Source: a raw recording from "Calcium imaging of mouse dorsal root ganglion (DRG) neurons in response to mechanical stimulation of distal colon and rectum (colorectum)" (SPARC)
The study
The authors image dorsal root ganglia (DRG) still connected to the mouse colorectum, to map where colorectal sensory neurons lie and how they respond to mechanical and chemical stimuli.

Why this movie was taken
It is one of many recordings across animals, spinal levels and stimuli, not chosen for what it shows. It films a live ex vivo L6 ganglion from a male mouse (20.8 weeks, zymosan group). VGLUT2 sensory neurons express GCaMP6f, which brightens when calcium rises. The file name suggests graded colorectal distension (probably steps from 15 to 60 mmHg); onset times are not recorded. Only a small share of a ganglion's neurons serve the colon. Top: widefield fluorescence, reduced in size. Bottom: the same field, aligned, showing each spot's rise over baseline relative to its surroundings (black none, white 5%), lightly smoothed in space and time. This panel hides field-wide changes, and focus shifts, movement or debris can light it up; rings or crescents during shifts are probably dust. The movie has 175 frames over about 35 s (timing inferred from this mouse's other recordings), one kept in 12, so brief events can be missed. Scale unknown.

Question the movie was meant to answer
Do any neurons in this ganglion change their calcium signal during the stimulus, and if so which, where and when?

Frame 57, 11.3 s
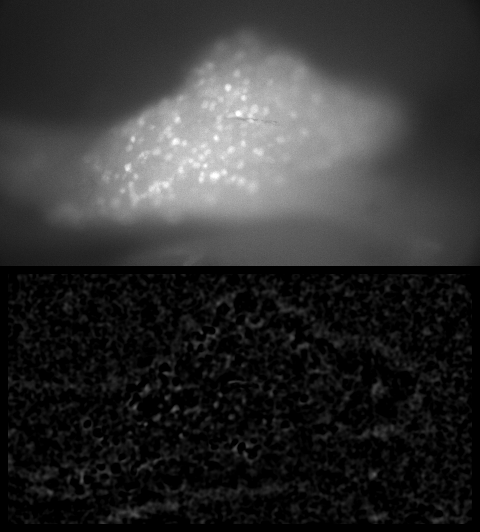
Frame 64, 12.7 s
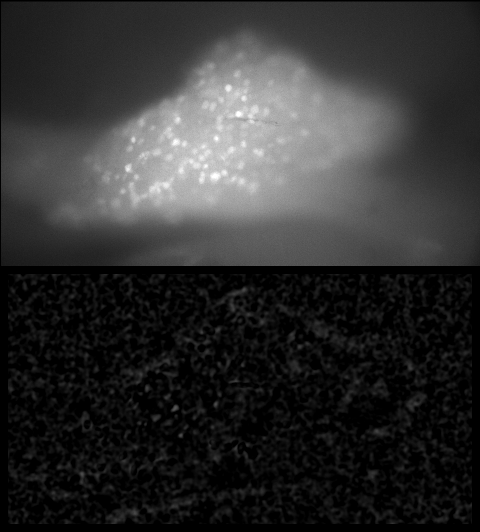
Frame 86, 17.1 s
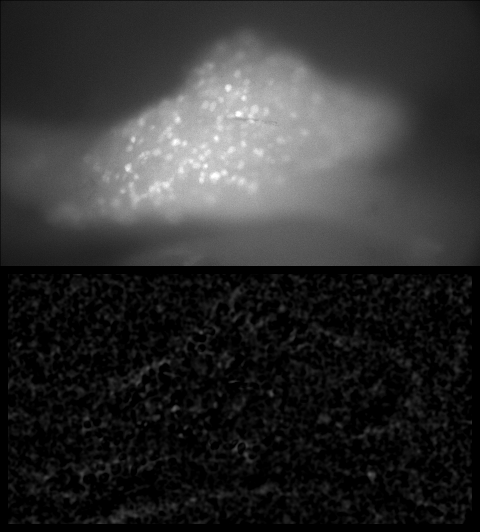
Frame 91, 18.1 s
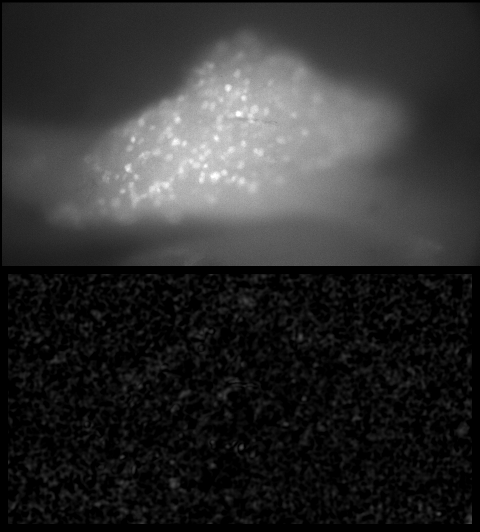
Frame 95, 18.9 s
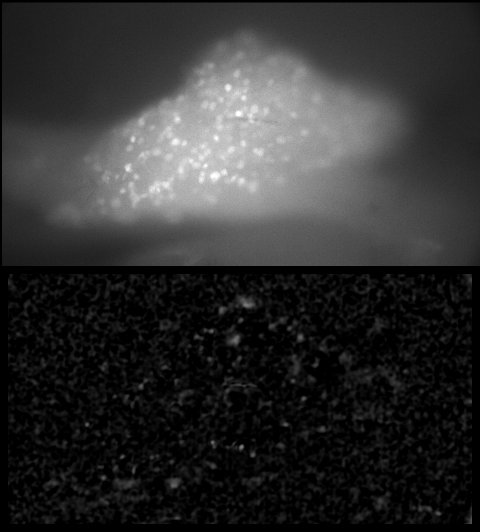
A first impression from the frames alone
A deep site rises about 1.6 to 2.4 s after each of the first three displacements: a possible delayed distension response. Frames and notes: the patch is present from about 7.0 to 8.8 s, climbs from about 13.5 s to a peak near 15.7 s, and rises weakly near 20.5 to 21.1 s. The ganglion shifts at about 5.4, 11.6 and 18.1 s, so each rise starts roughly 1.6, 1.9 and 2.4 s into a hold. The notes judged each episode alone as not marking an onset and never joined them into a repeat, and the summary does not list this site as a candidate. Shared tilt should appear with the shift, not 2 s later. Inference: axonal conduction over the short colorectal pathway should take well under a second, so a lag of this size would need a slow pressure ramp, a reflex contraction of the gut wall, a chemical mediator released by stretch, or chance. Against it: the patch is weak (about 1% at 8 s), it brightens again near 22.5 s at the end of the hold, and no comparable rise is evident in the fourth hold, where refocusing could mask it.

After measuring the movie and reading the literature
A sensory neuron brightens late during gut stretch
In one film of a mouse ganglion still wired to the gut, one blurred, cell-sized spot brightened about two to three seconds into three of four gut stretches, but not the strongest, and it also brightened once without stretch, so a true late response cannot be told from the cell's own slow rhythm.

What counts against a distension response comes first. The deciding tests, recorded pressure, repeats at this depth and a film without stimulus, cannot be run. The late rise appears in 3 of 4 holds in 1 film, fails in the strongest hold, is absent from 2 of 2 other testable distension films, and the same site rises once in a shear film, near the end of flow. With focus and motion regressed out, locking is unconvincing, p 0.07 to 0.34.

The observation itself holds. The ganglion moves in four growing steps of about five seconds, at 5.1, 11.4, 17.9 and 24.4 s, as in the laboratory's published protocol. At about (250,67) a compact blob brightens by 1.7 to 2.5% at its centre, broader and weaker than an in-focus active cell; that it is a neuron below focus is inference. In holds 1 to 3 it is brighter late than early by 5 to 10 times the spread of 728 other positions, the only such site in the film. Half-rise comes 1.7, 2.7 and 2.6 s after onset. It is present in the fluorescence panel before normalisation or filtering, so the display did not create it. Movement explains it poorly: hold 1 hardly creeps, hold 4 moves most and shows no rise, and no neighbour follows.

The cause is open. Randomly timed events would line up this well in about 0.6% of cases, before allowing for windows and a site picked after the fact. That argues against scattered firing but not against a rhythm: the three peaks are about 7.3 s apart, the lag lengthens from 3.35 to 4.8 s, and a 7.3-s cycle fits better than one near the 6.4-s step interval (R2 0.61 against 0.43). Three peaks cannot prove a rhythm. A neuron at (230,72) in the other distension film responds promptly at 4 of 4 steps, so pressure is not generally slow, although that cell does not repeat cleanly in the main film.

I favour ongoing slow activity (about 48%) over a late response (about 37%); wall creep, contraction or a mediator are untested. The nearest paper opened, PMC6513768, classes L6 neurons by threshold, and the passages I read name no late responder; spontaneous calcium activity in inflammation is known (PMC11017743). What is left is one site, three holds, one film.

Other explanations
1. Late distension response (about 37%). For: 3 of 4 holds, z 5-10, unique site, chance p about 0.006 before selection. Against: absent in the strongest hold, though the published muscular classes keep responding at higher pressure; lag varies; 0 of 2 other distension films; one rise in shear; regressed test p 0.07 to 0.34. Possible routes (wall creep, contraction, mediator) are untested; the 2021 Krebs recipe lists no nifedipine, so contraction is not excluded. A generally slow pressure ramp is unlikely: (230,72) in Lyr2 rises promptly, within about 0.8 s, at 4 of 4 steps. But that control does not repeat cleanly in the main film at (235,71): prompt z 3.0, -0.5, 8.4, 2.2.
2. Focus or tilt artefact (about 10%). For: slow creep in holds 2 and 3, weaker lock after regression. Against: isolated blob, no ring, no neighbour follows, hold 1 hardly creeps, hold 4 moves most and gives nothing.
3. Shadow of a neighbour near (235,71) (under 5%): correlation -0.24; blob centred on the site.
4. Noise (under 1%): checks.

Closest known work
Nearest opened: PMC6513768 (passages only): same laboratory, mouse L6, 5-s distension steps, same scoring rule; classes by threshold, no late responder in the passages seen. PMC7991386 (opened): same apparatus and stimulus, as above. PMC11017743 (opened, passages only): spontaneous calcium transients in mouse L4 DRG in inflammation, silenced by lidocaine on the nerve; same kind of ongoing activity, but in vivo, GCaMP6s, no gut stimulus. What is left as new: one site with late rises in 3 of 4 steps, cause undecided. Seen as abstracts only, not opened: PMC7811974 (spontaneous activity in S1/L6 C-nociceptive neurons, rat colitis) and PMC4983075 (bladder afferents depend on pressure history, cat). Searches for delayed colorectal responses found no direct match.

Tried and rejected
Lyr1 and Lyr2 as simultaneous planes (the paper describes two cameras): not supported, the cell near (308,92) is active at different times in the two films; treated as separate runs. First displacement trace counted borders at the wrong scale and showed false second jumps; corrected in a check. Best-lag circular-shift test is not specific: it also gives p 0.00 for (307,93) in Lyr2, a cell with one large event near 8 s, and for (296,98) in the main film, so it is not used as proof of locking. Survey regression over-corrects and was not used for timing. T13 as replicate: no clear steps. In 20200414, two weak prompt sites (z 3.2-4.9) lie at threshold and are not interpreted.
Processing: measurements used the upper fluorescence panel, re-aligned to subpixel, not the normalised lower panel, so the lower panel's baseline and smoothing did not create the rise. My own band-pass could shape weak signals, but the blob is also in unfiltered difference images. Keeping 1 frame in 12 hides brief spikes but is unlikely to make a local 2-s rise; size reduction and any resampling of the deposited file (a check says its frame rate and pixel size do not fit) leave absolute lags dependent on the inferred time base.

